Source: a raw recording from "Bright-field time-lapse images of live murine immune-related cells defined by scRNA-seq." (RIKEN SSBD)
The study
The depositors filmed single live mouse cells, then isolated each with an automated cell picker and profiled it by single-cell RNA sequencing, which assigned its type. One set covers three cell lines (T cell, leukemia, hematopoietic progenitor), the other primary blood CD4+ T, CD8+ T and B cells.

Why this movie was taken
It is one of many recordings pairing a cell's label-free appearance over time with its sequencing-defined type; it was not chosen for a particular event. This cell was assigned to the hematopoietic progenitor line; the three lines were apparently imaged as a mixture (inferred from the file name). Greyscale bright field, Nikon Ti2-E inverted microscope, 20x objective, one focal plane, no marker; brightness is optical contrast and depends on focus. 30 frames, 1 min apart, 0 to 29 min. The field is 32 x 32 µm, enlarged 4x to 0.08 µm per pixel, with one fixed contrast and no frames dropped or averaged. The crop appears re-centred on the cell in each frame (inferred), so travel across the dish cannot be read. No treatment, stimulus or control is recorded; medium, temperature and substrate are unknown.

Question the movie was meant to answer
What do the outline, size and internal texture of a single cell of this type look like in bright field, and do they change over 29 min?

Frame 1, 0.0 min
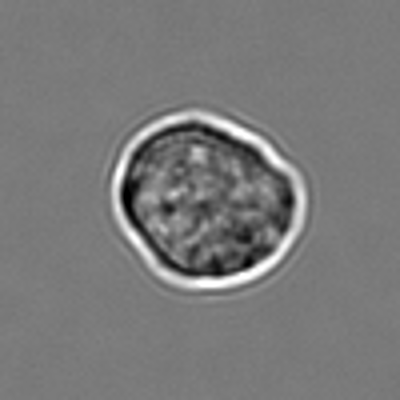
This is a single mouse cell of the hematopoietic progenitor line, a proliferating blood precursor that in culture generally grows in suspension or only loosely attached. In such cells a large nucleus typically fills much of the volume, leaving a thinner cytoplasm with mitochondria, vesicles and ribosomes. Beneath the plasma membrane, a cortex of actin and myosin II sets surface tension: even contraction rounds the cell, while local weakening or actin-driven pushing makes it bulge. With no label and no recorded stimulus, the movie probes what this machinery does unprompted over 29 min, and whether outline, size and texture are stable traits of the cell type.

At the start the cell is intact and probably alive, with a continuous, sharply refracting edge and no detached fragments or blebs. It spans roughly 15 µm by 13 µm at its bright rim, large enough for a growing progenitor. It is not a relaxed sphere: a shallow indentation sets off a blunt shoulder on one flank, and the opposite flank is flattened, so cortical tension or protrusion is probably uneven around it. There is no thin lamella or tail to show spreading or a migratory axis. The interior is granular throughout, consistent with organelles and uneven nuclear material, but no nuclear boundary can be resolved, so its cell-cycle stage stays open.

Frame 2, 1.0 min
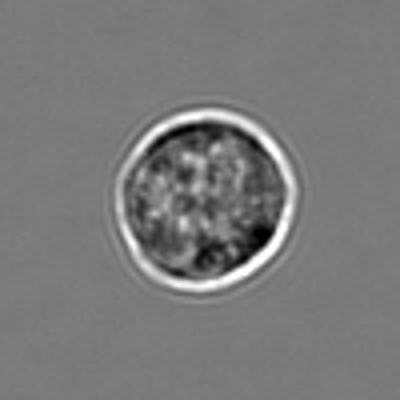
The cell has rounded up within a minute: the shoulder and the indentation beside it are gone, the flattened flank now curves outward, and the long axis has shortened by about 1 µm, leaving a nearly circular profile about 13.5 µm across with only faint corners. The shoulder was therefore a passing deformation rather than a fixed feature of this cell. Probably the actomyosin cortex evened out its tension and drew the bulge back, since cortical flow and actin turnover work over seconds to a minute. A loosely held cell could instead have rolled, turning the shoulder out of profile, and one focal plane cannot exclude this.

The granules have rearranged too, with few recognisable from the previous frame, and strongly contrasting material, including a ring-like body about 2 µm wide, now lies against one margin. It could be vesicles or a vacuole, but rolling or a focus shift could also bring it into view. The edge remains continuous and free of blebs, so nothing suggests injury.

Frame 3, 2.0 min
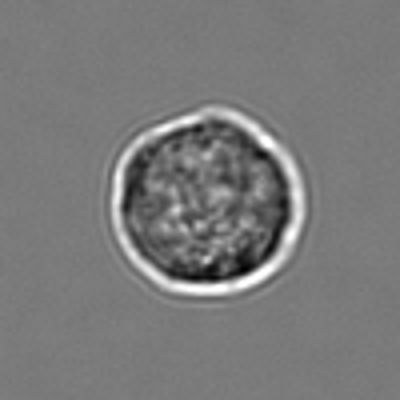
The cell has shifted its unevenness to a new place rather than settling: a low, blunt corner now projects from one margin, flanked by a nearly straight edge on one side and a slight dent on the other. Overall its outline departs from a circle no more than it did at 1 min, so the shape is about as round, with the irregularity gathered into one corner. Probably the actomyosin cortex keeps redistributing its tension, with a locally weaker patch or a small actin-driven push making the corner while stiffer neighbouring stretches stay flat. Slow rolling of an uneven cell would look similar.

The profile is also broader, by about 0.8 µm in mean diameter or roughly 11% in area. This need not mean swelling: a cell that flattens a little widens at constant volume, and a small focus shift could contribute.

The ring-like body can no longer be distinguished, and the strongly contrasting material beside it is reduced, so it was not a lasting feature at this focal plane. Vesicle movement, rolling or defocus could each explain that. The edge remains continuous, without detached blebs.

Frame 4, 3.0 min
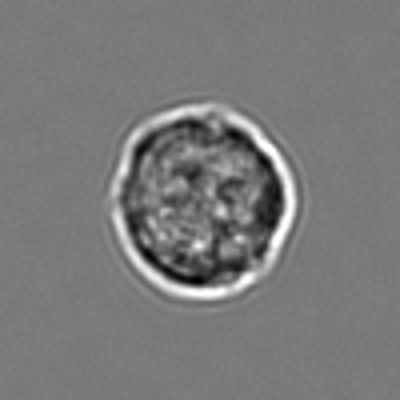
The cell keeps reshaping its surface instead of settling into a round form. The stretch beside the earlier corner has filled outward, blunting that corner, while a shallow dent has formed on a neighbouring flank and the opposite lower flank has straightened. The profile has narrowed by about 0.8 µm along one axis and lengthened by a similar amount across it, so it is now slightly oval but has kept the area it gained at 2 min. Uneven actomyosin tension, shifting around the cortex within a minute, probably explains the change of shape, although rolling still could. The retained area leaves flattening, slight swelling and a focus shift all open.

The bright edge is weaker at several places, where fine structure about 1 µm across meets the margin at two of them. These may be small membrane folds or ruffles, or vesicles just beneath the cortex; no bleb has detached.

The interior looks coarser, with curved dark patches and a smooth pale area nearly 2 µm wide near the straightened flank. The pale area might be a vacuole, but organelle movement, rotation or a focus change could each produce this texture.

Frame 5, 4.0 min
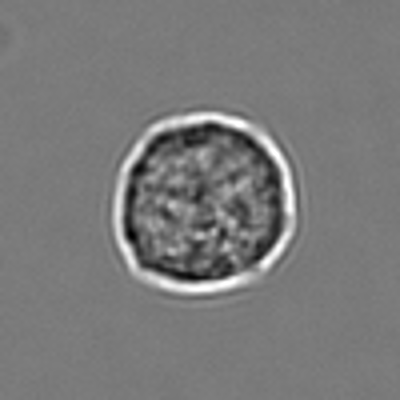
The cell has become more compact without becoming rounder. It has shortened by about 1.2 µm along its former long axis, and its profile has lost about 4% of its area, giving back roughly half of what it gained at 2 min, so most of that broadening was probably flattening or focus rather than growth. Its longest diameter now runs to a new blunt corner on the lower flank and exceeds the shortest by about 1 µm, and the outline is faintly polygonal, with straighter stretches meeting at blunt corners. Probably cortical actomyosin has pulled in the earlier elongation while staying locally uneven, though rolling could also present a shorter profile.

The fine structures at the margin have largely gone and the edge is more continuous there, with two weak stretches remaining on one side and a slight thinning at the new corner. That fits small folds being smoothed out or vesicles moving away, and no bleb has formed.

The interior is now finer and more even, without the curved dark patches or the smooth pale area. A lasting vacuole is therefore not supported, although organelle movement, rotation or a focus shift could have hidden one.

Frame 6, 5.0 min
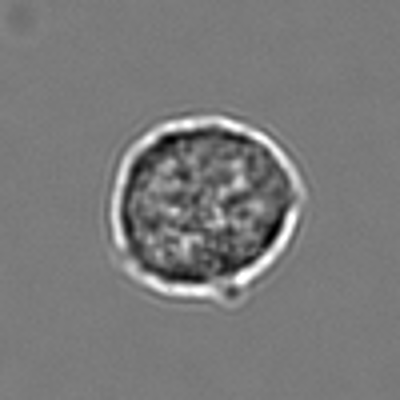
The cell is now making more local projections, and it does so without rolling over: most of the granule pattern keeps its place from 4 to 5 min, turned by only 5–10°, the clearest such carry-over so far. The projections therefore formed where they stand instead of being brought into profile. One flank has drawn out into a pointed corner, lengthening the cell by about 1 µm across that axis, and on the lower margin a knob about 1 µm wide with a dark centre stands just outside the edge. Both lie within 2–3 µm of weak stretches of the rim seen at 4 min. A third stretch, at the blunt lower corner of the previous minute, has become indented and its bright edge is interrupted.

Those weak stretches may have been places where the cortex was locally slack or the membrane folded, letting actin pushing or internal pressure move the surface outward. The knob could be a small bleb, a fold seen end-on, a shed vesicle or adhering debris; one frame cannot decide, and its attachment is unresolved.

Between these three sites the margin is intact, and the granules remain spread throughout, so an isolated knob is not evidence of cell death. Organelles that hold their places for a minute also suggest that transport alone rarely scrambles the whole pattern so fast.

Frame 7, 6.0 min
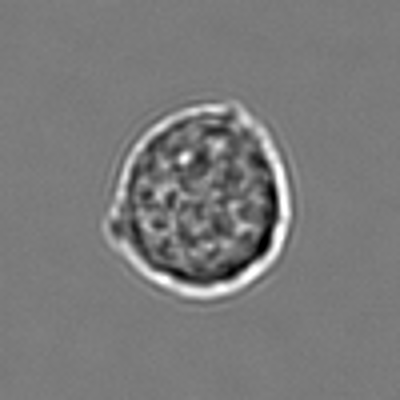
The cell has moved its surface activity to new places: the pointed corner and the lower knob are gone, their margins smooth or only faintly angled. A blunt corner now tapers the opposite end from the lower margin, and another knob has appeared within about 2 µm of the weak stretch left on the lower flank at 5 min. The overall profile has narrowed along one axis and lengthened by about 1 µm along the other, making it egg-shaped.

No single in-plane turn carries both old projections onto the new ones, so simple turning is insufficient. Probably the cortex retracts small projections while others form at slack patches, though out-of-plane rolling remains possible. The new knob's thin outer rim joins the cell's edge, favouring a bleb or membrane fold over loose debris. A thin line parallel to the margin beside the new corner may be a fold.

Discrete dark spots and one strongly refractile granule, each about 1 µm, now stand out. They are probably vesicles or lipid droplets, perhaps revealed by focus.

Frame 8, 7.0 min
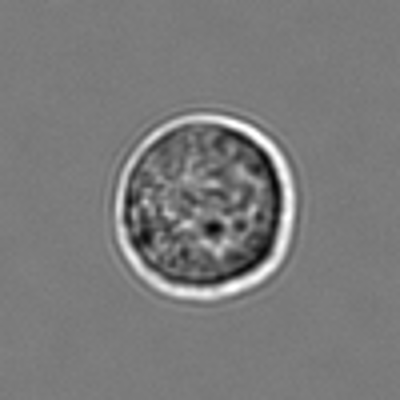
The cell has rounded up, more completely at its surface than at 1 min. The tapered corner and the flank knob have both gone, leaving a smooth, continuous edge, with only a slightly straightened stretch on the lower flank. The body has shortened by roughly 0.9 µm and broadened by about 0.4 µm at nearly the same area, so it has changed shape without clear shrinkage. Probably the actomyosin cortex reformed under the slack patches and pulled them in; in blebbing cells this retraction takes about 1–2 min (PMC4632591), so disappearance within a minute is at the fast end. No detached fragment is visible, which favours a retracted bleb or fold over shedding, though rolling could have hidden both projections. Two clear roundings, at 1 and 7 min, suggest that the deformations relax, but do not establish a rhythm.

The strongly refractile granule is gone; a dark body about 1 µm across, with two smaller ones beside it, lies some 6 µm from its former position. These may be vesicles or lipid droplets brought into view by rolling, transport or focus. Texture is finer toward the opposite end, possibly over the nucleus, but no nuclear boundary is resolved.

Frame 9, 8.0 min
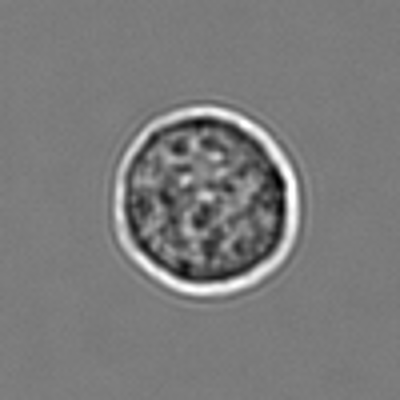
The cell stays rounded for a second minute, so the relaxed state can persist rather than being only a brief stop between deformations. Its surface is still not evenly curved: two upper stretches have straightened slightly and a blunt corner now sits on one flank, while the bright edge stays continuous, with no knob or bleb. Probably cortical actomyosin tension is now mild enough in its unevenness to facet the cell without letting a patch bulge out. The profile is broader by less than 0.5 µm, too little to indicate swelling.

The interior has changed far more than the outline. The prominent dark body and its two neighbours can no longer be identified, and several dark and bright granules about 1 µm across now lie toward the opposite end. Such wholesale rearrangement inside a nearly unchanged profile favours rolling or a focus shift over individual vesicle transport, although cytoplasmic stirring could contribute. Because that formerly finer-textured end now looks granular, the earlier suggestion that the nucleus lay there is weakened.

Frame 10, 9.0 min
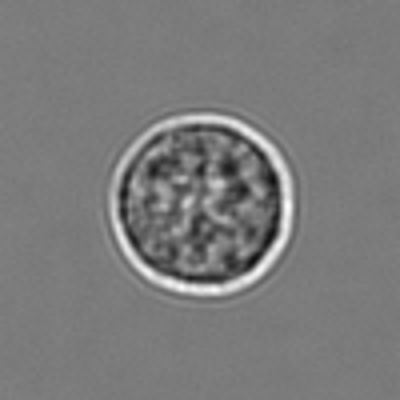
The cell stays rounded for a third minute and becomes the most nearly circular it has been, shortening by about 0.5 µm along its longer axis with little change in width. The blunt corner on its flank has softened and the upper stretches curve more evenly, though a short facet remains on the lower flank. Its edge is continuous, without knobs or blebs. Probably cortical actomyosin is holding a fairly uniform tension, with only mild local differences left. This rounded state is both rounder and longer lasting than the brief one at 1 min. So small a shortening does not show volume loss.

The interior again changes more than the outline. Bright granules and a curved pale strand lie near the centre, but no small turn or shared shift carries the pattern of 8 min onto this one, so individual bodies cannot be followed. Since the granules kept their places from 4 to 5 min, rolling or a focus change is a likelier cause of such complete turnover than vesicle transport alone, and a nearly circular cell could roll without altering its outline. No nuclear boundary is resolved.

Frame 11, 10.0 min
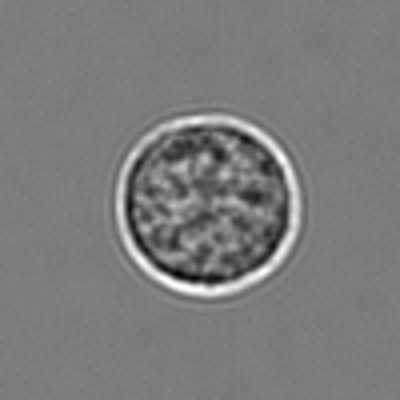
The cell holds its rounded form for a fourth minute, with length and width each changing by no more than about 0.2 µm. The short facet on its lower flank has softened, and the continuous edge carries no knob or bleb. Cortical actomyosin is therefore probably keeping tension nearly balanced around the surface, a steadier state than the minute-by-minute reshaping before 7 min. A tiny inward nick at the lower margin could be a membrane fold or a granule against the cortex, but it is near the resolution limit.

The interior keeps changing beneath this quiet outline. Its coarse dark and pale patches cannot be matched to those of 9 min by any small turn or common shift, so neither a bulk drift nor a direction of rocking can be read from them. Rolling of an almost circular cell, a focus change or mixing of the cytoplasm could each renew the pattern. A steady surface therefore does not mean that the cell, or its contents, is standing still.

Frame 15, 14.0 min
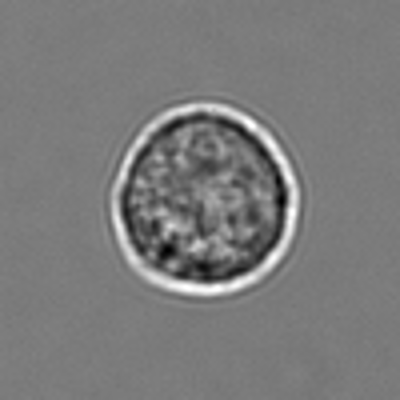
The cell has left its long rounded phase and is deforming again. A blunt corner with straighter neighbouring flanks appeared by 11 min and softened over the next two minutes as the cell became slightly more compact. By 14 min one end had drawn out into a taper with straightened sides meeting blunt shoulders. The lengthening, about 1.4 µm, came in that last minute, so the cortex probably lost its even tension quickly. The edge stays continuous and bleb-free.

The profile also widened by about 0.5 µm between 13 and 14 min, so that its area rose by roughly 13%. Growth or swelling is unlikely to be that quick; flattening, rolling or a focus change, which the thicker bright rim also suggests, fits better.

Bright granules near the centre at 12 min gave way to one off-centre at 13 min, now gone, while a dark body lies near the lower margin. One side has stayed more granular than the other since 13 min. Organelles may be gathered there, with the nucleus under the smoother part, but no nuclear boundary shows.

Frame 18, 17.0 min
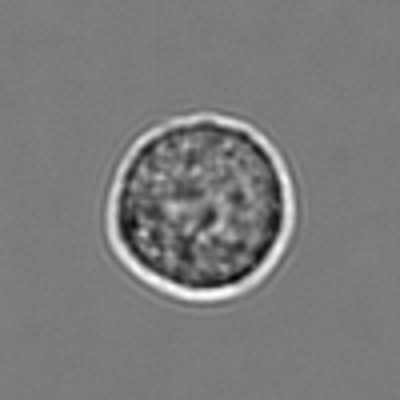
The cell stays in a gently deforming state, pulling in its taper without returning to an evenly curved outline. Between 14 and 15 min the taper gave way to a faceted, many-cornered profile while much of the granule pattern kept its place, so the surface itself reshaped; the cell did not roll into a new view. By 17 min it is about 0.4 µm shorter at nearly unchanged width, so this is reshaping rather than clear volume loss.

One flattened lower flank, bounded by a blunt corner, has persisted since 15 min. A locally stiffer or tenser cortical patch probably holds it so. Its steady position argues against substantial turning about the viewing axis over those two minutes. By 17 min the opposite margin has raised a low peak, about 2 µm wide, near an uneven edge seen a minute earlier, perhaps a small fold or early protrusion.

After 15 min the interior changed faster: pale strands converging near the centre were gone by 16 min. They could mark folds of the nucleus or organelle-poor cytoplasm, but a focus change is equally plausible. Granules again look coarser beside the flattened flank, weakly supporting the earlier organelle asymmetry.

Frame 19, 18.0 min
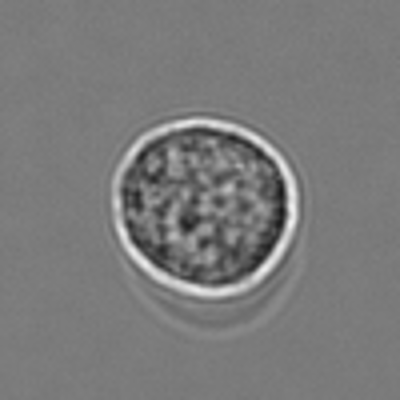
The cell has pulled in the low peak and become slightly squatter, about 0.7 µm shorter at nearly unchanged width. The cortex probably took up this small slack fold or protrusion within a minute. The flattened lower flank persists, supporting a locally stiffer patch and little rolling about the viewing axis.

A faint crescent now lies about 3.5 µm beyond the lower margin. It could be a broad, organelle-free bleb or thin lamella, but it closely parallels the cell's outline, spans nearly half its perimeter and leaves the bright edge beneath it unbroken. These features fit a displaced ghost image better, perhaps from cell movement during exposure, so I would not call it a protrusion unless further frames show more than a copy of the outline.

The coarse bright granules beside the flattened flank are gone and the texture is more even, weakening the suggested organelle asymmetry. The bright rim is also thinner, so a focus change could explain this. A dark body about 1 µm across lies near the centre, possibly one seen there at 17 min.

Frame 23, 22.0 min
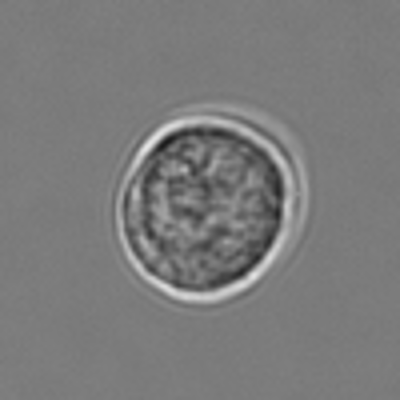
The cell keeps deforming gently without breaching its surface. Between 18 and 19 min it lengthened by nearly 1 µm and became angular, with straighter flanks converging on a blunt lower end; by 20–21 min those corners had softened. At 22 min it is about 0.5 µm narrower and longer than at 18 min. Probably cortical actomyosin tension became briefly uneven and then redistributed, though a small roll could contribute; there is no clear volume loss or bleb.

The crescent was gone at 19 min, but a fainter one lies close against the cell at 20 min and others follow at 21 and 22 min, each on a different side and only about 1.3–1.5 µm out. At 20 and 22 min a matching arc lies just inside the opposite margin, as a displaced second image would produce, and the main rim has lost about a quarter of its usual contrast, as if part of it had gone into the copy. This favours cell motion during exposure over a lamella, and the inner arc should not be read as a nuclear boundary. A straightened upper flank at 22 min lies where the two outlines run together, so it need not belong to the cell.

Coarse dark and pale bodies gathered on one side at 20 min, possibly vesicles, but had largely dispersed or left focus a minute later. The finer texture at 22 min may partly be image overlap.

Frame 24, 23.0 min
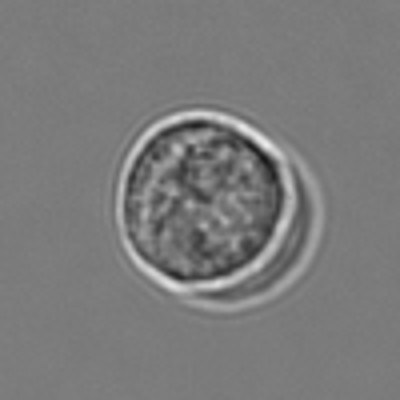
The cell may be deforming slightly again, but little of this can be trusted. Its body is at most 0.4 µm shorter at nearly unchanged width, and blunt corners now end the straightened upper flank and a lower flank. Uneven actomyosin tension could facet it this way, yet both corners lie where a new crescent meets the margin, and the straight flanks run along the direction of the crescent's displacement, so image overlap may create them.

The crescent reaches about 2.7 µm beyond the cell and is the strongest so far. A broad bleb, its membrane lifted off the cortex, deserves consideration, as does a thin lamella. However, a dome that wide would hold a large share of the cell's volume, and the body has shrunk very little; its bright edge also continues beneath the crescent. The crescent's curve and endpoints match a fainter copy of the outline shifted sideways, and a faint pale arc lies about 2.5 µm inside the opposite margin, where the far side of that copy should fall. Motion during exposure therefore remains likelier.

Short dark bodies now stand out near the centre, possibly organelles revealed by focus.

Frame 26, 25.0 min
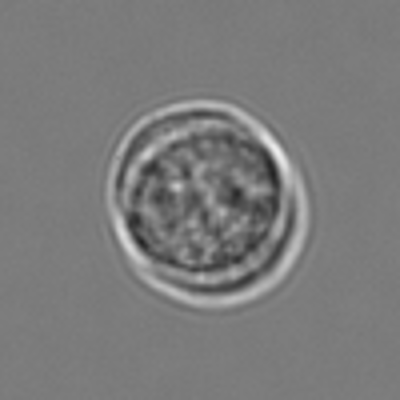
The cell has probably kept its size and rounded form, even though the combined outline now looks about 2 µm larger. By 25 min two closed outlines, each roughly 14.2 µm across, cross at opposite flanks about 2.2 µm apart; the arc inside the upper margin and the one inside the lower margin complete them. Two equal copies of one cell explain this better than swelling, a bleb lifting off the cortex or a cytoplasm shrinking from its membrane, none of which would give matched, crossing outlines. At 24 and 25 min the paired rims are each much weaker than a normal rim and together come to about its usual contrast. A second cell lying partly beneath should bring a full rim of its own, so this sharing argues against one.

The crescent lasted through 24 min, but it remained a copy of the outline, so its persistence does not make it a protrusion. Its similar offset over three frames weakens the explanation of chance motion during each exposure; exposures blended after a small displacement of the cell fit better.

The upper flank still looks straight, but two displaced outlines share a tangent exactly there and on the opposite lower flank, so neither can be taken as a stiffer cortical patch. Overlap makes the corners and granules unreliable, and the inner arcs are not a nuclear boundary.

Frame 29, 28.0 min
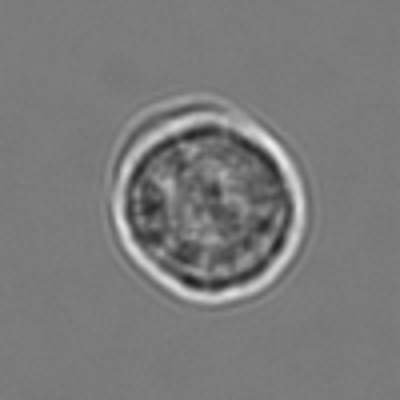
The cell is resolving into one intact body of about the same size, roughly 14.3 µm across at its bright rim, so the larger combined outline at 25 min was not growth or swelling. One of the two outlines strengthens while the other fades to a crescent beyond the upper margin, and its matching arc inside the lower margin fades with it. As one rim gains contrast the other loses it. That paired exchange fits a changing blend of two displaced exposures better than a retracting bleb or a second cell underneath.

The upper flank and a lower flank still look straight, the lower one meeting its neighbour at a blunt corner. Both lie where the two outlines run together, so overlap alone could straighten them; tenser stretches of cortical actomyosin are possible but cannot be shown while the copies remain.

By 28 min, dark patches lie mostly toward the periphery around a finer centre, perhaps organelles around the nucleus. No nuclear boundary is resolved, and focus or the leftover inner arc could mimic this pattern.

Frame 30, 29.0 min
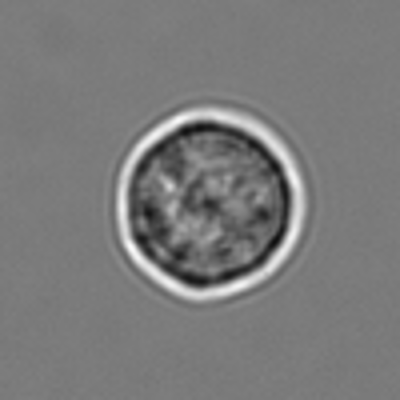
The cell ends the recording intact and nearly circular, about as round as in its quiet minutes at 9 and 10 min, and about 14.2 µm across at its bright rim. The crescent and its matching inner arc have vanished together while the cell body barely changed, further supporting displaced image copies over a bleb or lamella. Without that overlap the upper flank curves almost as much as the rest of the margin, so its straightness at 22–28 min probably came mostly from the overlap. One blunt lower corner and a shallow flattening beside it remain, and these do belong to the cell; slightly uneven cortical actomyosin tension is a plausible cause.

Several internal bodies can probably be followed this time: a bright granule and dark patches on opposite sides keep their places to within about 1 µm, arguing against substantial rolling in this minute. They may be organelles around a nucleus, but a dark central body and the lack of a nuclear boundary leave that open.

Across 29 min, approximate size and surface integrity proved steadier than outline or texture; the cell neither divided nor visibly died.

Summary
This hematopoietic progenitor cell stayed intact and roughly 13.5–14.5 µm across for 29 min while its surface kept deforming gently. In cells generally, an actin–myosin II cortex under the membrane sets surface tension, and cortical actin typically turns over within a few tens of seconds (PMC6080608): even tension rounds the cell, and slack or actively pushed patches bulge. Such shifts probably explain what happened here, though none of these molecules was labelled.

From 0 to 6 min the cell was restless: a shoulder at 0 min, brief rounding at 1 min, shifting blunt corners at 2–4 min, a pointed corner and 1 µm knob at 5 min, and another knob at 6 min. It rounded at 7 min, was most circular at 9–10 min and changed little until 13 min. By 14 min it had tapered; it then stayed mildly uneven, was angular at 19 min, and ended nearly circular with one blunt corner. Crescents beyond the margin, at 18 min and from 20 to 28 min, were probably displaced image copies, not protrusions: paired rims shared the contrast of one, and similar doubled outlines occur in other recordings of the set. The granule pattern clearly carried over in only two minutes (4–5 and 14–15 min), and probably at 28–29 min. The cell neither divided nor visibly died.

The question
The movie answers this partly. The outline is clear: rounded, with a mostly continuous refracting edge and no lasting lamella or tail, varying from shouldered (0 min) to knobbed (5 min), nearly circular (9 and 29 min) and angular (19 min). Size is fairly clear: mean diameter fluctuated by about 1 µm without a convincing trend. Its profile area rose by 11–13% within a minute at 2 and 14 min and fell back over the next minutes, more likely flattening or focus than growth. Overlap (strongest at 24–26 min) limits precision, and volume cannot be measured. Texture was granular throughout, but its pattern changed between most frames. Because organelles could hold their places for a minute, rolling or focus probably caused many of the complete changes, but one plane cannot separate them, and no nucleus was resolved. One cell cannot show which features typify this line; another progenitor cell from the same plate deformed much more, with several knobs at once.

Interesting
1. Surface activity came in phases: restless until 6 min, quiet at 7–13 min, then moderately active. Cortical contractility may switch between states. The phases are fairly certain up to 19 min, the cause is not. Longer recordings of many cells with actin and myosin reporters, with and without a myosin inhibitor, would test it.

2. Small knobs appeared near weakened stretches of the edge at 5 and 6 min and were gone by 7 min. The granules kept their places from 4 to 5 min, so the first knob was not rolled into view. The knobs could be tiny blebs that the cortex reforms beneath and retracts, which takes 1–2 min in other cells (PMC4632591); folds, vesicles or debris remain possible, so confidence is moderate. Imaging membrane and actin together every few seconds in three dimensions would show whether membrane separates from cortex.

3. One flattened lower flank kept its place from about 15 to 19 min while the rest of the outline changed. It may mark stiffer or tenser cortex, or a point where the margin was held to the dish. Its persistence is fairly sure, the cause is a guess. The straighter flanks at 22–28 min are not good evidence for the same thing, because overlapping images would straighten the outline there. Local stiffness probing and contact-sensitive imaging would separate the causes.

